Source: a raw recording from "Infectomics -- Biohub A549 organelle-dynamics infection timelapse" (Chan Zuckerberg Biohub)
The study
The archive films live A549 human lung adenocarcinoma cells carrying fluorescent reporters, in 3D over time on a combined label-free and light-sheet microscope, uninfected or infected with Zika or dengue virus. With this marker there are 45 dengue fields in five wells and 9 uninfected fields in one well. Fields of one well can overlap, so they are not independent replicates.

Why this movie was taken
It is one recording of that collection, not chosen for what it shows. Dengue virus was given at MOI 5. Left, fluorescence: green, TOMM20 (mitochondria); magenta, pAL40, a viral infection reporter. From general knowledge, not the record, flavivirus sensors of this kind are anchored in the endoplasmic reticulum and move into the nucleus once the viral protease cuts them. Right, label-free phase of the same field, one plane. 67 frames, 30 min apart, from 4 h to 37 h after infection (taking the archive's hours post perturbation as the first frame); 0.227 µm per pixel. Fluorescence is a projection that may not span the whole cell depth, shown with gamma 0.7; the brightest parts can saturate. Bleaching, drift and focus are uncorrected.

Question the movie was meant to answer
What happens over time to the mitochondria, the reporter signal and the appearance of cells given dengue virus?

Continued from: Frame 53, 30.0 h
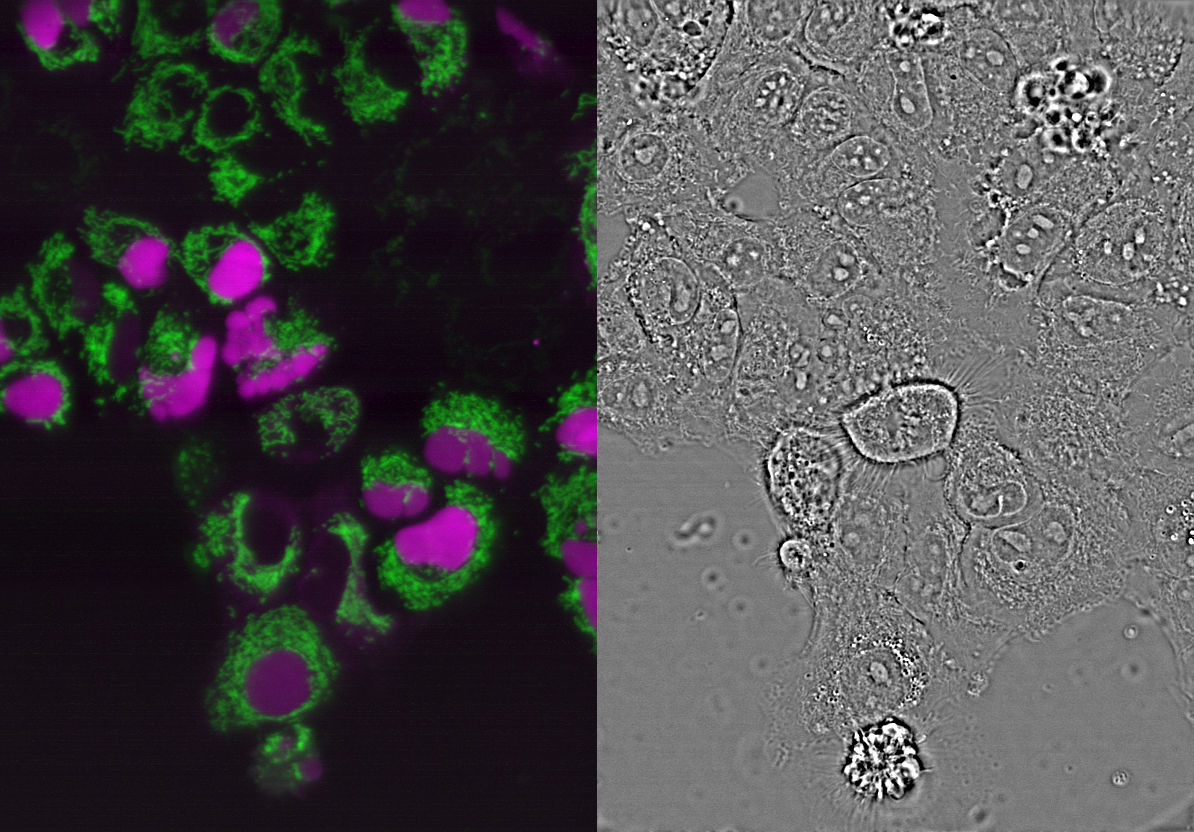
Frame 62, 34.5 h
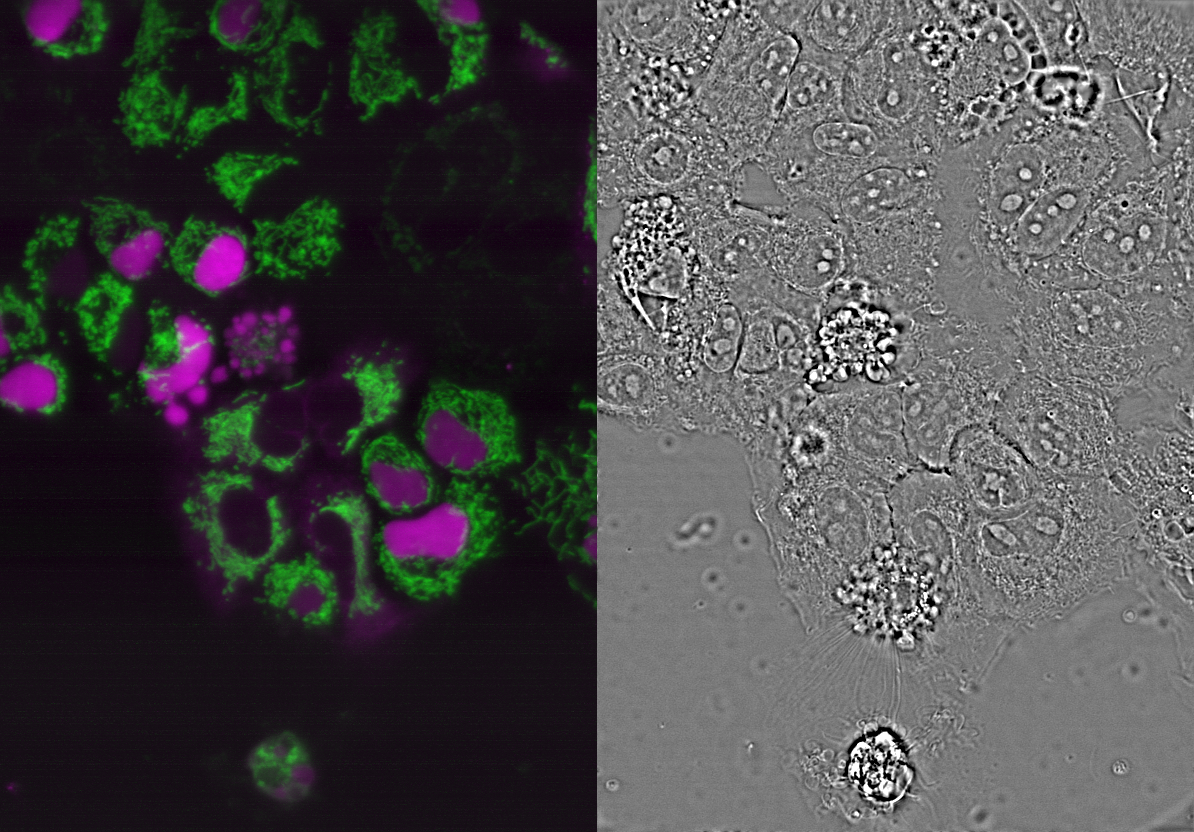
Two more reporter-bearing cells collapse at the end of this interval, with little visible warning. The flat cell's right daughter, still spread at 34.0 h with a many-lobed nucleus and mitochondria, is by 34.5 h a blebbed heap holding small, dimmer reporter spheres and TOMM20 specks. This resembles apoptosis, with some reporter probably lost or leaked. Its deformed nucleus had persisted for hours, so mitotic or DNA damage is as plausible a cause as dengue. The surviving lowest cell shrinks onto long retraction fibres over the same half hour. Its nucleus is much smaller but still holds reporter, which favours early death over mitosis, and mitochondria remain around it.

A droplet-bearing cell at the right edge declines more gradually. From 33.0 h its dense network loosens into sparse, separate tubules, and by 34.0 h its cytoplasm turns coarsely granular, so stress there precedes any collapse.

The reporter-poor cell near the centre was indeed dividing: two daughters appear by 30.5 h, and their mitochondrial rings open into crescents beside dark nuclei. The right-of-cluster daughters' nuclei regain smoother outlines, so that lobing was largely reversible. Most other surviving networks stay tubular, and a cell at the left with faint nuclear reporter turns coarsely granular, fate unknown.

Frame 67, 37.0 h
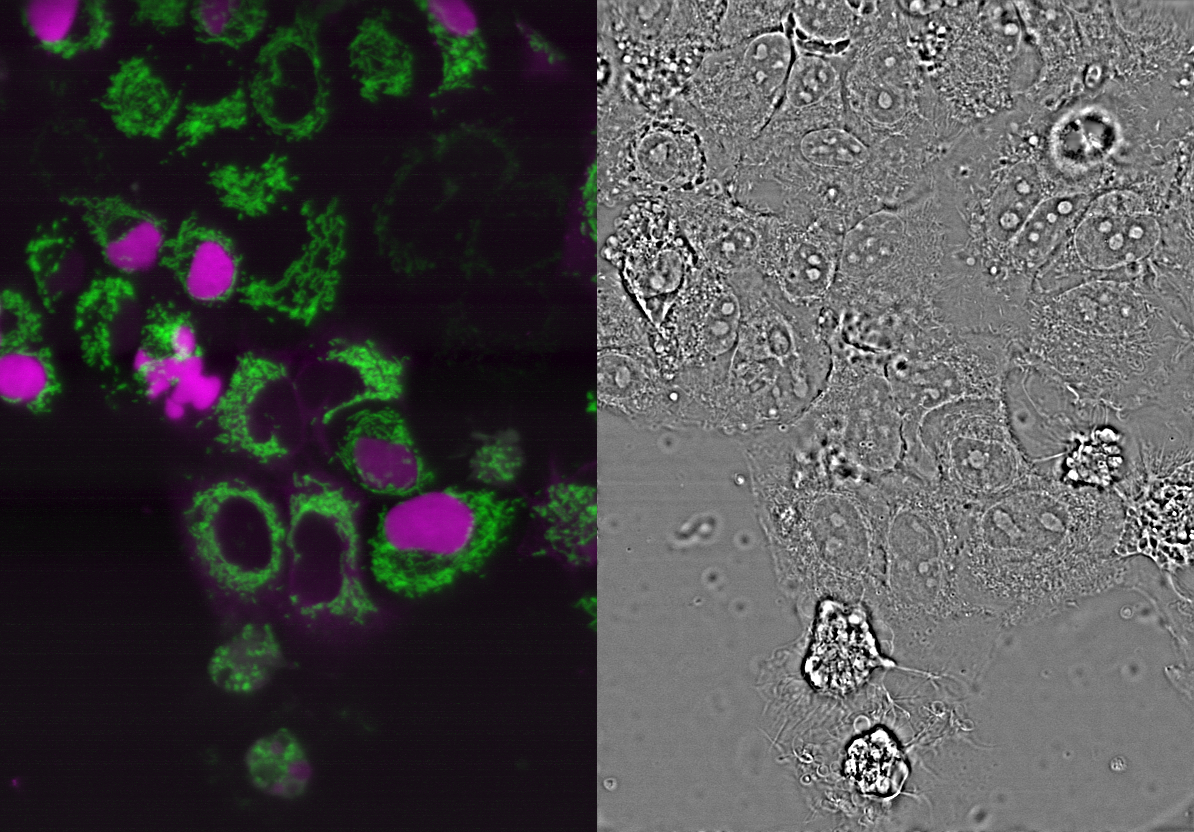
Cell death now dominates at the cluster's edge. The lowest cell's shrinkage was early death: by 35.0 h it is a blebbed heap, with some reporter in the blebs, and by 37.0 h it is a compact body with TOMM20 specks and little reporter left. A moderately reporter-filled cell at the cluster's right, with a mitochondrial network at 35.5 h, collapses by 36.0 h onto retraction fibres. Both resemble apoptosis. The flat cell's dead daughter loses its fluorescence by 36.0 h, leaving debris, perhaps through lysis or detachment.

The declining right-edge cell contracts. At 35.5 h reporter lies through its cytoplasm instead of standing out in the nucleus, as expected if the nuclear barrier fails, and its sparse tubules become short pieces by 36.5 h. It is probably dying.

The flat cell's left daughter survives with a many-lobed nucleus, while the brightest right-hand nucleus becomes smoothly oval. Most survivors keep tubular mitochondria, much like cells in uninfected fields at this age, where reporter stays outside the nuclei. Protease cleavage therefore explains the nuclear reporter best. Death struck reporter-rich and reporter-poor cells, and shrunken bodies also occur in uninfected fields, so dengue's part in each death remains unproven.

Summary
These A549 cells keep dividing while a soluble reporter moves into many nuclei. At 4 h the reporter is mostly cytoplasmic, with faint nuclear haze. Nuclear signal draws level with its surroundings at 8.5 h in the first cells and clearly exceeds them by 10 h; the two lowest cells follow on their own clocks, the upper starting near 12 h. As nuclei brighten, the perinuclear pool falls. Cleavage by dengue's NS2B-NS3 protease, then nuclear import, explains this best. Mitosis supports a soluble pool: the large, flat cell's reporter spreads at 14.0 h and refills its daughters' nuclei by 15.0 h, so some brightening reflects re-import.

Cells divide from 5 h to about 30.5 h, whether reporter-rich or reporter-poor. Their mitochondria shorten around mitosis in some, ring the new nuclei, then shift to one side. Non-dividing cells keep largely tubular networks.

Apoptosis-like collapse begins at 19.0 h and becomes more frequent after 28 h. By 37 h both lowest cells and one at the cluster's right are shrunken, blebbed bodies with TOMM20 specks.

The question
The reporter answer is clear. At 10-19 h about a third of detected nuclei exceed their surroundings by over 30%; in three uninfected fields from one well, at most 4% do so from 10 h onward. Two other dengue fields show the same shift. In another study a similar sensor entered nuclei from about 8 h of dengue infection, but not with inactive protease [PMC9640912].

Mitochondria show no general, infection-linked fragmentation or elongation: networks look and measure much as in uninfected fields, and TOMM20 dims by a third or more in both, probably partly by bleaching. Networks do loosen or shorten in two cells shortly before collapse or apparent dying (28.5 h; 33-36.5 h). Cells flatten, divide, turn granular reversibly, or collapse.

Death is not assigned to dengue. It strikes reporter-rich and reporter-poor cells, uninfected fields also contain some dead bodies, and a dark nucleus does not prove absence of infection where reporter is low. Viral staining and a protease-resistant reporter are needed.

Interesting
1. Several reporter-bearing daughters form lobed nuclei (right edge, 13 h; flat cell, 16-37 h), while others regain smoother outlines. Faulty segregation, weakened lamina or microtubule pulling could cause this. A viral link is uncertain: nuclei in another dengue field are mostly oval, and uninfected nuclei lack the reporter that makes lobes easy to see. Image histone and lamin markers with and without dengue or protease inhibitor, and perturb microtubules.

2. One spread daughter's reporter floods its cytoplasm at 18.5 h and returns by 19.0 h. Transient nuclear rupture is probable, from one event; it could expose DNA to cGAS, which other work finds with BAF at ruptures [PMC9617480]. Image an independent nuclear-import marker with BAF or cGAS every minute.

3. The lowest pair's droplets diverge. The lower cell's become small and scattered by 23 h, before it dies at 29 h; the upper's loosen but still form a perinuclear arc at 29-34 h, before it dies at 35 h. Dengue can deplete lipid droplets by autophagy [PMC3185800], but both nuclei carried reporter, so depletion did not simply follow it. Confidence is low. Track a lipid dye with NS3 staining, block lipophagy, and compare uninfected cells.

